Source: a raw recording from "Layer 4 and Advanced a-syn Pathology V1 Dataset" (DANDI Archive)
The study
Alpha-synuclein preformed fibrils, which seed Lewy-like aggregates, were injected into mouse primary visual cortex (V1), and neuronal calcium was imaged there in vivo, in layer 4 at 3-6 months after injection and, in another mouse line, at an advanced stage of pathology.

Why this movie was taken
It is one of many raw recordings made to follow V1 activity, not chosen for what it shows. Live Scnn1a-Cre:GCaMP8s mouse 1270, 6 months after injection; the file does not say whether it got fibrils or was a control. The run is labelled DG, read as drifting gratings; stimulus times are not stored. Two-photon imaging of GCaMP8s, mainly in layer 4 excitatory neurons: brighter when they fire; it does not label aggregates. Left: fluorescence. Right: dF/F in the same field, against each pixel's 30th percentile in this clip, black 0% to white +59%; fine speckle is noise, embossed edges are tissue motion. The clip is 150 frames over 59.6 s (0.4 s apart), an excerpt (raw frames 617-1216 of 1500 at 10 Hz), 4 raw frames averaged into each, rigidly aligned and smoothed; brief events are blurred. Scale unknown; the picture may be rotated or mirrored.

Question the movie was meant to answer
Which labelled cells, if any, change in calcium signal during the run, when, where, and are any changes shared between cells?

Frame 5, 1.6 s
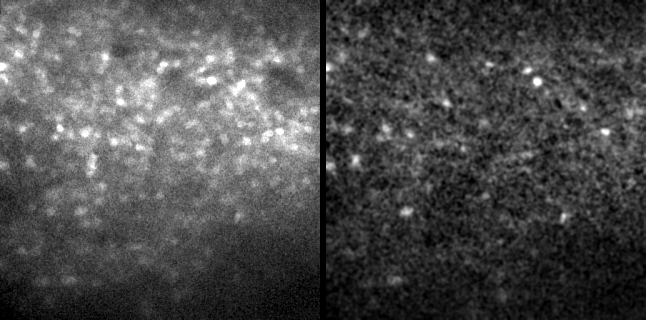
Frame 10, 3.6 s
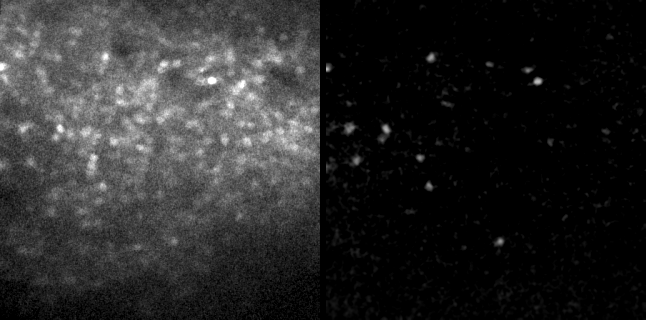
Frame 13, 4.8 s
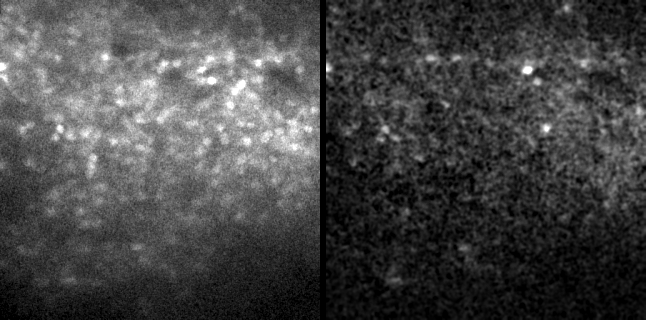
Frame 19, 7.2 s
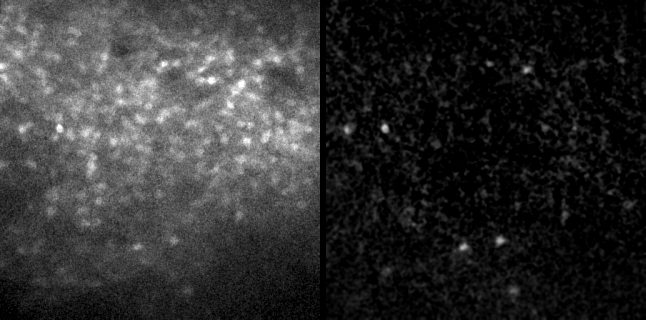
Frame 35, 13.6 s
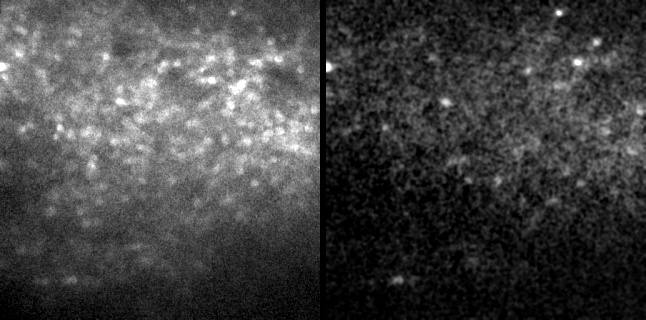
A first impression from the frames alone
Part of one ensemble seems to be recruited twice, about 36 s apart and in a similar order. Matched by eye, the vessel-side soma bright from 1.2 s is the one bright from 37.6 s. The lower soma that fires at 2.0 s is the one that joins at 38.0 s. The dim-region cell seen from 2.8 s to 3.6 s matches the one at 38.8-39.2 s, and a dim-margin cell seen at 1.6 s matches one at 38.8-39.2 s. Onset lags for the first three cells are about 36 s, nine times the 4 s period in the summary. The notes record the pieces but link only the vessel-side cell. Inference: the same grating, or a similar part of a stimulus list, came round again, and neurons with related tuning responded with similar relative delays. The match is partial: the lower soma's close neighbour and several cells active at 0-4 s are absent at 38 s, the dim-margin cell comes earlier the first time, and the dim-region cell also appears near 7 and 27 s. Coincidence after selection by eye is therefore possible.

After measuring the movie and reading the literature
Four neurons coincide twice; no replayed ensemble shown
Four mouse visual-cortex neurons do light up together twice about 36 seconds apart, but most other active cells differ and matches this good turn up by chance somewhere in a recording of this size.

The first reader saw four layer 4 neurons brighten near 1-4 s and again near 37-39 s, and read this as part of one ensemble recruited twice, in a similar order, because a grating or similar stimulus returned. The decisive test, a stimulus log, cannot be run: stimulus times are not stored. The full 150 s run was not available either.

The cell matching is right in 4 of 4 cases. Event centroids agree within 0.1-0.6 px, and an overlay of the two cycles shows these four as the clearest shared spots. Lags of 36.0-36.8 s can be measured in three. The vessel-side cell was already active when the clip began, and the lower and dim-margin cells swap order.

Most of the active population does not return. Of 215 active cells, 42 start in the first window, 21 in the second and 7 in both, against 4.1 expected (p=0.087). Order across the seven is not preserved (rho 0.11). Whole-pattern similarity for this pair ranks 27th of 78, z 1.04, and 0 of 5 pairs at 36 s stand out.

One result favours the first reader. Taken alone, this pair has more cells with matching delays than shuffles give, at all four onset thresholds (p 0.007-0.03). But the pair was found by eye. Allowing for any cycle pair, shuffled recordings do as well in 61-99% of runs; allowing only 36 s pairs, in 3-15%. That leaves a modest hint, not a demonstration. I first thought a 4 s stimulus rhythm explained the similar delays; keeping that rhythm in the shuffles raises the expected matches only from 1.70 to 2.04, so it contributes little.

The test can find recurrence. Four other pairs in this movie exceed the corrected limit, at 12 and 20 s, and copying eight cells' responses is caught in 73% of trials. Copying four is never caught at that limit, so a four-cell recurrence is untested. In the three other grating movies 3 of 15 pairs at 36 s exceed it, similar to 35 of 234 at all lags, so 36 s is not special.

Chance selection is the best reading (about 70%); a few similarly tuned cells answering a returning grating is the main rival (about 27%). Nearly all mouse layer 4 cells respond to gratings (PMC7092962), so that rival would be ordinary, and shuffle-tested V1 ensembles are known (PMC8376248). The source paper was not found. The coincidence is real; an ensemble replayed in order is not supported, and nothing here bears on alpha-synuclein.

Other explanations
1. The same or a similar grating returned and a few similarly tuned cells answered again: about 27%. For: single-pair p 0.007-0.03; a 4.0 s strongest period in 3 of 4 grating movies and 0 of 2 spontaneous ones; other pairs recur in this movie (4 of 78 above the limit, at 12 and 20 s, best z 5.1). Against: most active cells differ; 0 of 5 pairs at 36 s exceed the limit; z falls from 1.04 to 0.17 without the named cells, though removing the best matches must lower it. Deciding test, the stimulus log, cannot be run: not stored.
2. An intrinsic ensemble replaying an ordered sequence: 1-2%. Against: rho 0.11, order swapped, and cells fire separately at other times.
3. Motion, display or processing artefact: under 2% for the events. Events are compact and fixed; residual shifts are at most 0.5 px; no consecutive frame is duplicated. Projection does not apply, as these are single-plane frames (inference). Averaging 4 raw frames limits timing to 0.4 s, so lags agreeing within 0.8 s and close orderings are coarse. The excerpt starts during the first vessel-cell event and hides its onset. The 30th-percentile baseline and clipping alter amplitude, not location.

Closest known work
Nearest: PMC8376248 (opened in part), ensembles in awake mouse V1 layer 2/3 with 2 s gratings, tested against shuffles. Same: repeated coactive groups in V1. Differs: layer 2/3, 50 known repeats, shuffle test passed. Nothing is left here as new.
PMC7092962 (opened in part): around 90% of mouse V1 layer 4 neurons respond to gratings, with broad tuning. Partial overlap between grating trials is then unsurprising (inference). Differs: no ensemble sequence.
PMC10212951 (opened in part): stimulus-specific rank-order sequences in monkey V1 and V4. Differs: electrophysiology, natural scenes, much faster; order is not reproduced here.
PMC8643497 (opened in part): raised activity and synchrony after alpha-synuclein fibrils. Differs: layer 2/3 somatosensory cortex, no gratings.
PMC2599887 (not opened; title and abstract opening only): significance of precisely repeated synaptic patterns.

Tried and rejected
Against my reading: single-pair delay matches p 0.007-0.03; overlap of 5 against 2.1 expected at the strictest threshold, p=0.045; episode template at the 95th percentile of later start times (r 0.105, best 0.127), a comparison that mixes 4 s phases; raw lag profiles show excess similarity at 36 s in mouse 1095's grating run (z 6.3) and mouse 1270's spontaneous run (z 3.3), falling to 2.2 and 0.4 after high-pass filtering.
With it: main movie at 36 s z -1.5 raw and 1.1 high-passed; average-image correlation of the two cycles -0.16, rank 39 of 78.
Rejected: left-panel traces of the vessel cell (saturated); a first lag analysis that returned NaN; cross-run cell matching. My earlier argument that 4 s pacing explains the delays is largely withdrawn.
Limit: permutation nulls treat cells as independent, so large z values, including those in other movies, are probably inflated. The clip is 600 of 1500 raw frames; the full-run test proposed by the first reader could not be run.

